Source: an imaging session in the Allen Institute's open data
# A motor cortex neuron that rarely earns two rewards in a row

For 23 minutes, one neuron in a mouse's motor cortex controlled the animal's access to water. When the cell burst, a spout slid towards the mouth. One might expect each success to make the next more likely, but the opposite happened. The neuron earned water on 41% of trials that followed a failure and on only 10% of trials that followed a reward.

The surrounding cells behaved differently. Most of them rose and fell together in brief surges, and the cells most tied to the group were more active on the trial after a reward. The controlling neuron stood apart. It tended to begin its bursts when the others were quiet, and they rose about a second later if the burst moved the spout. Yet after a reward it seldom burst even when its neighbours were quiet, so their surges do not explain its lull. Some lingering consequence of success may push the two in opposite directions. That is a hypothesis from one session in one mouse. The measurements behind it follow.

## The circuit and the task

Layer 2/3 of primary motor cortex combines sensory and other long-range input with local recurrent activity, and excites the deeper layers that send commands out of cortex. A brain-computer interface gives one of its cells, the conditioned neuron, a known consequence in the world. In published work with this task, mice improved within tens of trials, the conditioned neuron's response roughly doubled by trial 40, and most other cells changed little (Daie and colleagues, bioRxiv 2026, PMC12991118).

This mouse was a one-year-old female whose excitatory neurons made the calcium indicator GCaMP6s. The conditioned neuron and 21 other hand-picked cells were imaged 125 micrometres deep, about 19 times a second. Activity is given as the percentage rise in fluorescence above a cell's baseline, and differences are in percentage points. A "burst" is a rise of more than 50% in the conditioned neuron. A "surge" is an event in which at least half of the other cells exceed 25% together.

A tone began each trial. Whenever the conditioned neuron's brightness passed a threshold, the spout stepped closer, faster for a brighter signal. Eleven steps within 10 seconds brought it 6 mm forward, where a lick released water. The next trial waited for the neuron's signal to be low, and the spout withdrew just before the tone.

A blue light is a special feature of this session. A pulse, typically 2.3 seconds long, followed every completed trial, starting at once after a miss and a little over two seconds after a reward. No cells could be seen while it was on. The mouse had received two brain injections months earlier, but their contents are not recorded, so what the light was meant to act on is unknown. Before the task came four minutes of rest, then two minutes in which matching gaps in the signal indicate light pulses alone.

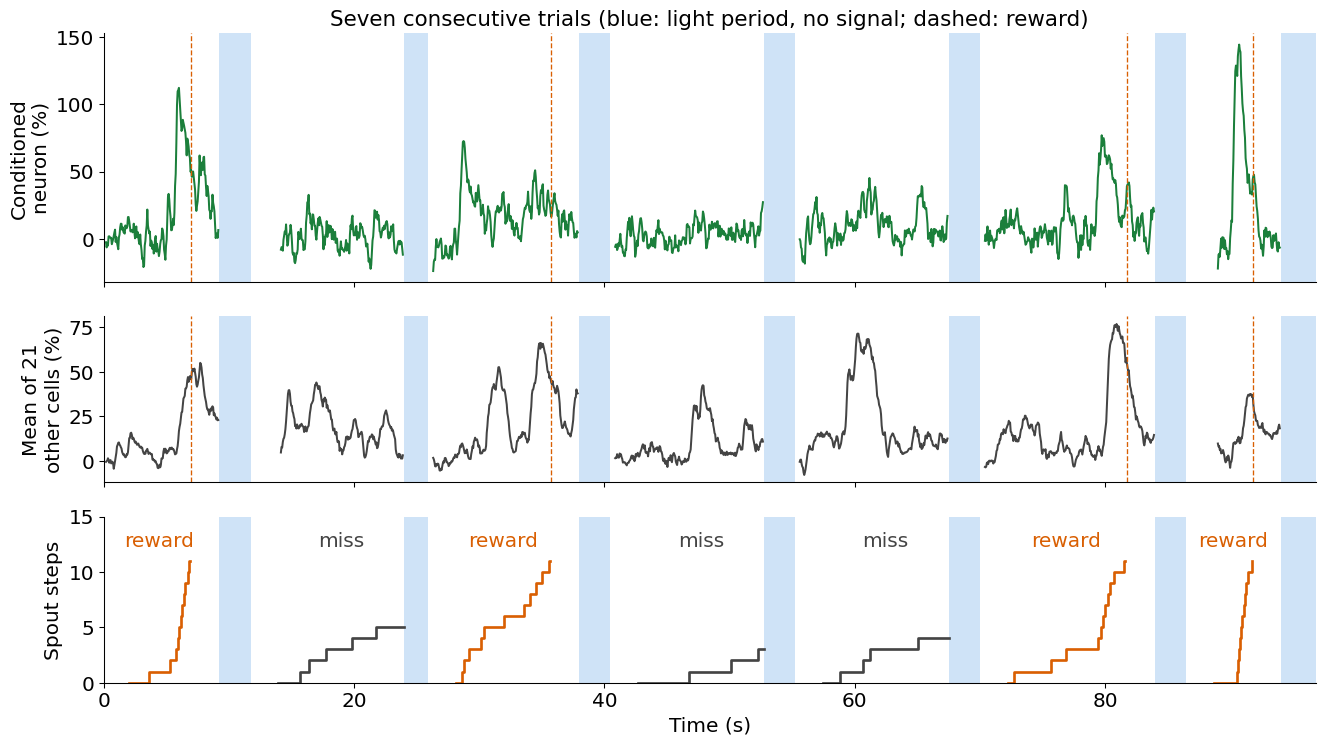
The loop worked as intended. Spout steps followed the conditioned neuron's signal by about one image, or 50 ms, and that signal alone predicted the outcome of 93 of the 97 completed trials. The mouse earned 31 rewards, a median 5.5 seconds after the tone. A burst occurred in 30 of those 31 trials and in 8 of the 66 misses. The stretch above, which includes one of the rare back-to-back successes, also shows the other cells surging on missed trials while the spout stalls short of halfway.

## 1. After a reward, the conditioned neuron bursts less for one trial

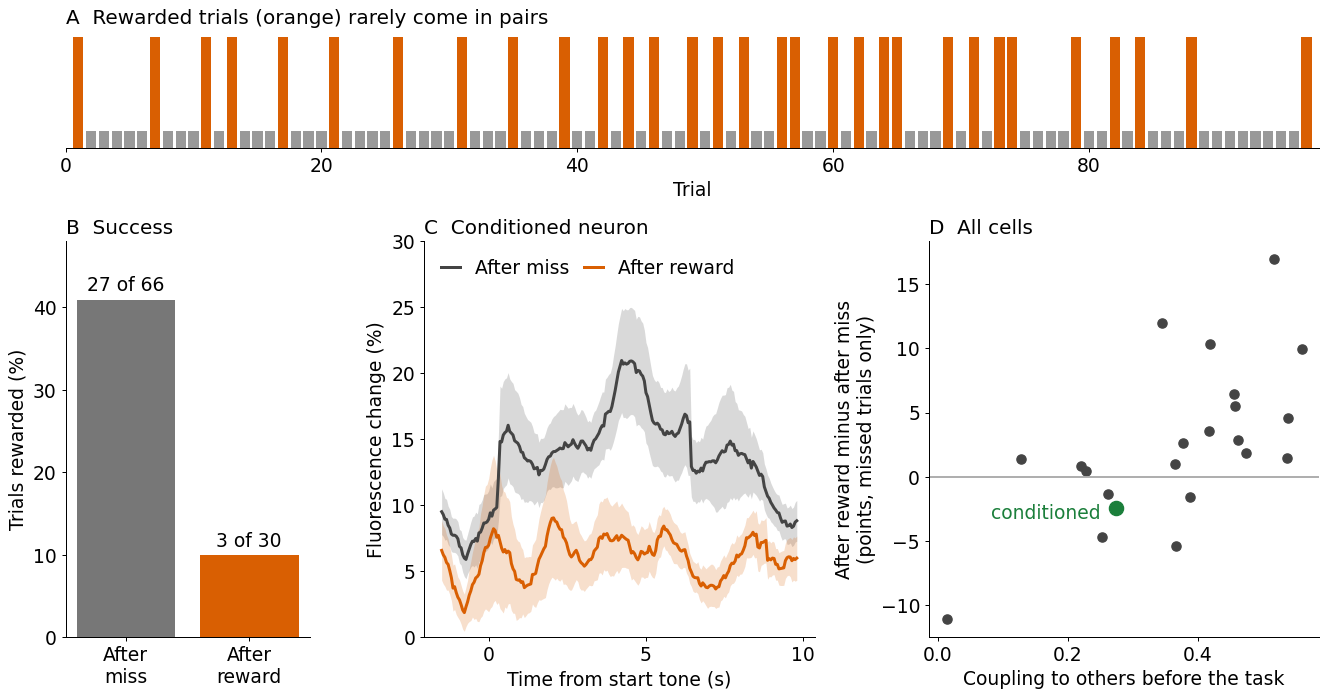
Rewards came in consecutive trials only three times, where a random ordering would give between nine and ten such pairs (p about 0.001). Success followed 3 of 30 rewards and 27 of 66 misses. The pattern held in both halves of the session. It was also short-lived: two trials after a reward, success was back to 33%, against 31% two trials after a miss.

The conditioned neuron burst 0.6 times a minute during trials that followed a reward, and 3.6 times a minute during trials that followed a miss. Those trials began about seven seconds after the water, so the lull extended to roughly 17 seconds after reward. For the largest bursts alone the contrast pointed the same way but was not statistically secure. Nor was the silence unbroken. In the short pause before the tone, the cell burst after 4 of the 31 rewards, about as often as after misses.

Several dull explanations fit poorly. The light pulse and the wait between light and tone had the same median lengths after both outcomes. The tissue's average position differed by less than half a micrometre. The neuron's brightness between bursts was only about 2% lower after reward, far too little to hide events that typically approached a doubling of its fluorescence.

A neuron might simply need time to recover from its own burst. Yet 5 to 17 seconds after an unrewarded burst, this cell burst 4.9 times a minute, against 1.4 times a minute over the same interval after a reward (p = 0.02, from just 15 events). That favours an effect of reward or drinking. It does not settle the matter, because unrewarded bursts were only about half as large.

## 2. The most sociable cells are more active after a reward

The lull did not extend across the circuit. Cells differed in their coupling, meaning how closely each one followed the average of the others. Coupling was a stable trait: its ranking before the task predicted its ranking during the task (rank correlation 0.79).

Coupling measured before the task also predicted how a cell behaved after reward (panel D above). The comparison uses only missed trials, so that a new reward cannot create the difference. The seven most coupled cells averaged 20% when the previous trial had been rewarded and 14% when it had not (p = 0.02). The seven least coupled averaged 14% in both cases. Across the 21 cells, stronger coupling went with a larger increase (rank correlation 0.63, p = 0.02 against shuffled trial histories). The least coupled cell of all moved in the same direction as the conditioned neuron, falling by 11 points.

This trace of the last outcome was weak on any single trial. No individual cell passed correction for multiple comparisons, and the 21 cells together could not reliably identify the previous outcome on held-out trials. It is best read as a bias in the circuit's state. One possible source is a spell of arousal or fidgeting after drinking, which would favour cells that receive a strong shared input.

## 3. Shared surges multiply in the task, and the conditioned neuron barely joins them

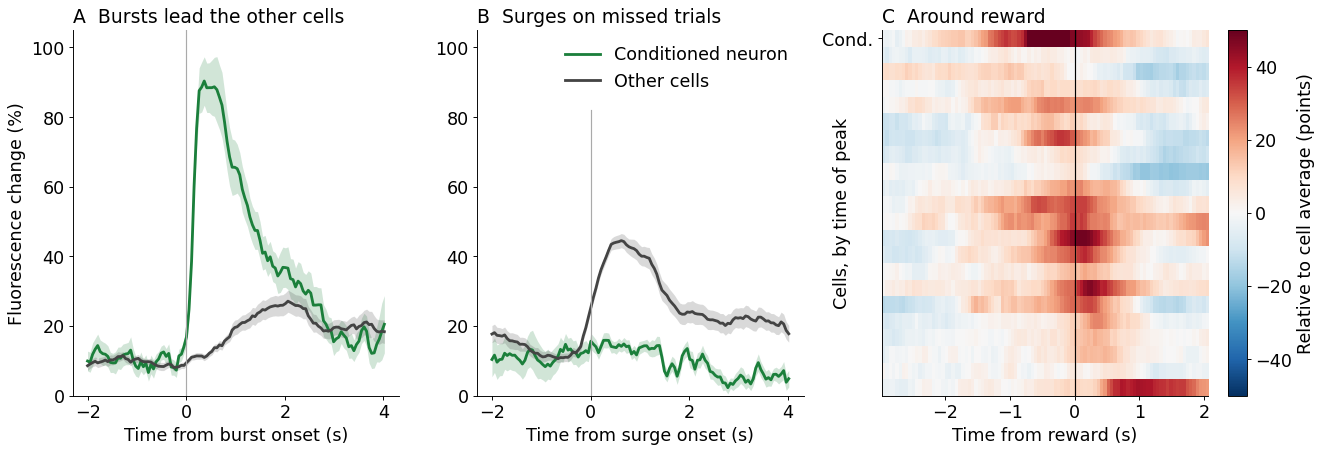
Surges occurred 1.1 times a minute at rest, 1.3 times a minute with light pulses alone, and 4.7 times a minute during the task. They typically lasted 1.5 seconds. The conditioned neuron's burst rate changed much less, from 2.0 a minute at rest to 2.8 both with light alone and in the task. The rates before the task rest on few events, but the task appears to have engaged mainly a pattern of activity that did not move the spout.

During surges on missed trials, the median cell rose by 25 points and the most responsive by 83, while the conditioned neuron rose by about 4 (panel B). Choosing missed trials favours that result, but the task as a whole agrees. The conditioned neuron's coupling was 0.16, the third lowest of the 22 cells, against a median of 0.41 for the others. Before the task it had been less extreme, at 0.27 and seventh lowest.

The neuron tended to start its bursts in quiet moments. In the 1.5 seconds before a burst, the other cells averaged 9%, below the 14% of comparable moments (p = 0.003). None of its 43 bursts with a visible onset began during a surge, although chance predicts only about three (p about 0.03).

This preference is too weak to explain the lull after reward. The other cells were quiet, averaging below 20%, for 67% of trial time after a reward and 79% after a miss. Within those quiet stretches the conditioned neuron still burst only about once a minute after a reward, against four times a minute after a miss (p = 0.006).

The tissue moved more during surges. Its sideways displacement, sampled about every two seconds, was typically 0.5 micrometres against 0.2 otherwise. Shifts that small are unlikely to create the signal, but they hint that the mouse was moving. Glow from surrounding axons and dendrites probably contributes to surges. It cannot easily be the whole signal, because one cell rose by less than one point while others rose by more than 60.

Movement-related activity is widespread in the mouse brain and especially strong in motor regions (Nature Neuroscience 2025, PMC12779545), so bouts of body movement are a natural guess for the surges. Inhibition recruited during those bouts could keep the conditioned neuron from bursting. Neither body movement nor inhibitory cells could be examined here. Weak coupling also need not mean irrelevance to movement: in rat motor cortex, weakly coupled neurons were the ones more closely tied to the body (Nature Communications 2019, PMC6450901).

## 4. The other cells follow a burst about a second later, if the spout moves

The conditioned neuron reached its peak about 0.4 seconds after a burst began (panel A above). In the first half second the other cells hardly changed, going from 9% to 11%. They reached half of their eventual rise at one second and peaked at two. They rose after 37 of the 42 bursts that could be followed that long, by about three times as much as after equally quiet moments without a burst. A full surge began within three seconds of 49% of bursts, compared with 20% of random moments.

No other recorded cell led the circuit in this way. When the others fired, the population generally rose at the same time. The population's further rise after the first half second was 13 points for the conditioned neuron, and less than 3 points for any other cell.

A second is far too long for a direct synaptic connection. The likely route runs through the outside world: the neuron bursts, the spout rushes forward, the mouse notices and prepares to drink, and motor cortex becomes active. Water itself was not required, since the rise reached a similar peak after bursts during a trial that brought no reward in the next three seconds.

Bursts that left the spout still support this route. After 17 large bursts that drove the spout, the other cells climbed from 13% to 28%. After nine bursts between trials that produced no step, they went from 13% to 10%, even though four of those bursts were very large, at 140% to 270%. At rest, only two of six bursts were followed by a rise. These events are few, and those between trials came soon after the light, so an internal sequence in which this neuron fires ahead of a movement remains possible.

## 5. Most cells build up as the spout arrives, and few follow the drinking

Within half a second either side of reward, 15 of the 21 other cells were significantly more active than at random times (panel C above). Their average had been climbing for about 1.5 seconds, and 13 cells were already raised in the half second before the water. This is therefore largely the rise that follows a burst and the spout's approach. It peaked at 35%, about 0.2 seconds after the water, and then fell. The conditioned neuron had peaked half a second earlier, as the task's design would lead one to expect.

Between 1.2 and 2.1 seconds after reward, the mouse was still licking more than six times a second, yet the population had returned to its ordinary level of about 14%. Only two cells remained significantly raised, and four had dropped below their usual activity. One of the two was distinctive. It rose after the water, peaked about a second later, and held at 44% during continued drinking. It did not respond during the single dry licking bout that could be seen in full.

These cells therefore seem more concerned with the approach to drinking than with sustained licking. Spout arrival, first lick and water fell within a few tenths of a second of each other, so their separate contributions cannot be distinguished.

## 6. Large bursts became more common, but control stayed poor and the feedback was noisy

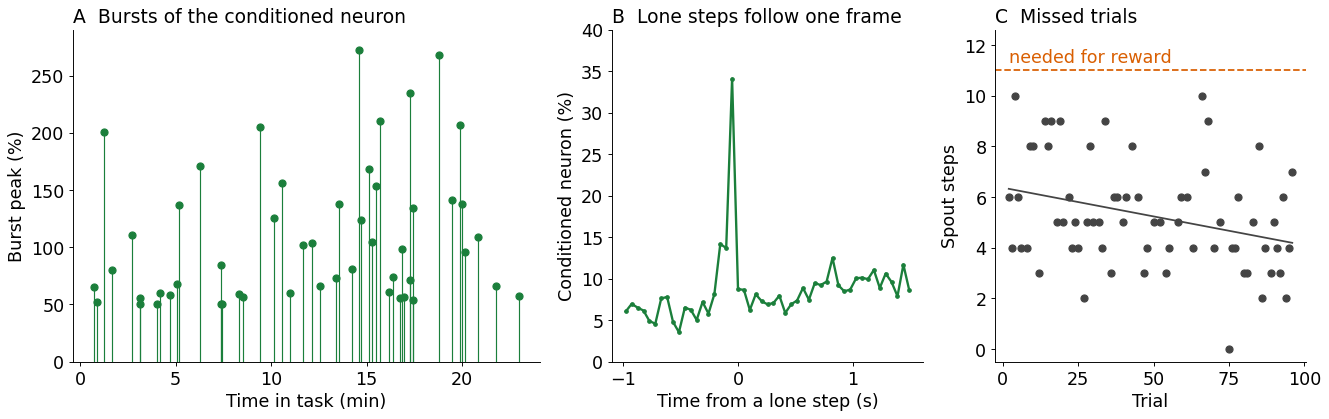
The conditioned neuron's median burst grew from 63% in the first half of the task to 104% in the second (trend over time, p = 0.04), although the trend disappears if the smallest bursts are left out. Bursts above 80% increased from 8 to 19 without themselves becoming larger. Success rose from 27% to 37%, a difference well within chance, and only 5 of the last 23 trials were rewarded. The cell also did not concentrate its bursts where they counted. It began about 2.5 a minute while the spout could move and about 3 a minute between trials.

Much of what the spout reported was not bursting at all. Of 696 steps, 57% occurred outside even small bursts, as did 85% of the steps on missed trials. The threshold lay within the flicker of the measurement, so about 6% of images crossed it while the cell was quiet. Lone steps followed a blip lasting essentially one image (panel B), much too brief for this indicator's response to a spike. In a simulation of the spout, random noise of the measured size yielded three or four steps per trial and no rewards. Real missed trials averaged 5.3 steps.

The circuit barely registered these lone steps. After 192 of them, the other cells changed by 1.2 points, with a standard error of 0.8. A fast run of steps is probably the informative event for the mouse.

The task also became harder, although its rules were fixed after the opening trials. The neuron's baseline faded by 8%, and steps on missed trials fell from 5.9 in the first third to 4.7 in the last. With brightness held constant in the simulation, the cell's activity would have won 19% of ten-second periods in the first half of the task and 33% in the second. Resting activity gives no firm benchmark: it would have won about one period in ten at that brightness, but half or more at the cell's actual, brighter resting baseline. Modest learning, partly hidden by fading, is plausible. A drift in the animal's state could produce the same numbers.

## 7. What follows the light depends on what preceded it

The blue light left no consistent excitation behind. Before the task, the other cells stood at about 20% and 50% just after the first two pulses, but averaged under 10% after the next ten. That resembles a fading reaction to something new, although the cells were already fairly active before those first two pulses.

During the task, the other cells averaged 10% just after the light on missed trials, down from 16% just before it. After the light on rewarded trials, with the spout still at the mouth, they averaged 17%. One cell made the distinction sharply, reaching 48% after rewarded trials and 6% after misses (p < 0.001, allowing for the number of cells tested). It had been at only 15% during drinking, so it switched on at some point while hidden from view. Licking typically ended about three seconds after reward, within that hidden period, and this cell may signal the end of drinking or the movement that follows.

No trial omitted the light. The dip after misses could thus reflect suppression by light, the mouse settling down, or recovery of the detector. An interaction between light and reward could also contribute to the conditioned neuron's lull.

## What the session suggests

This session shows a weakly coupled neuron that tends to start its bursts in quiet moments, is followed a second later by the other recorded cells when it moves the spout, and bursts less on the trial after a reward. Strongly coupled cells lean the other way over that same trial, but their surges take up too little time to account for the lull.

One guess joins these observations. Drinking may leave the mouse in a state, lasting some 15 seconds, that favours the strongly coupled cells and separately withdraws drive from the one that matters. If so, how easily a neuron can be conditioned should depend partly on whether the consequences of reward excite or silence it. Free water given between trials should then produce the same lull without any preceding burst, and a longer pause after reward should remove the alternation between success and failure.

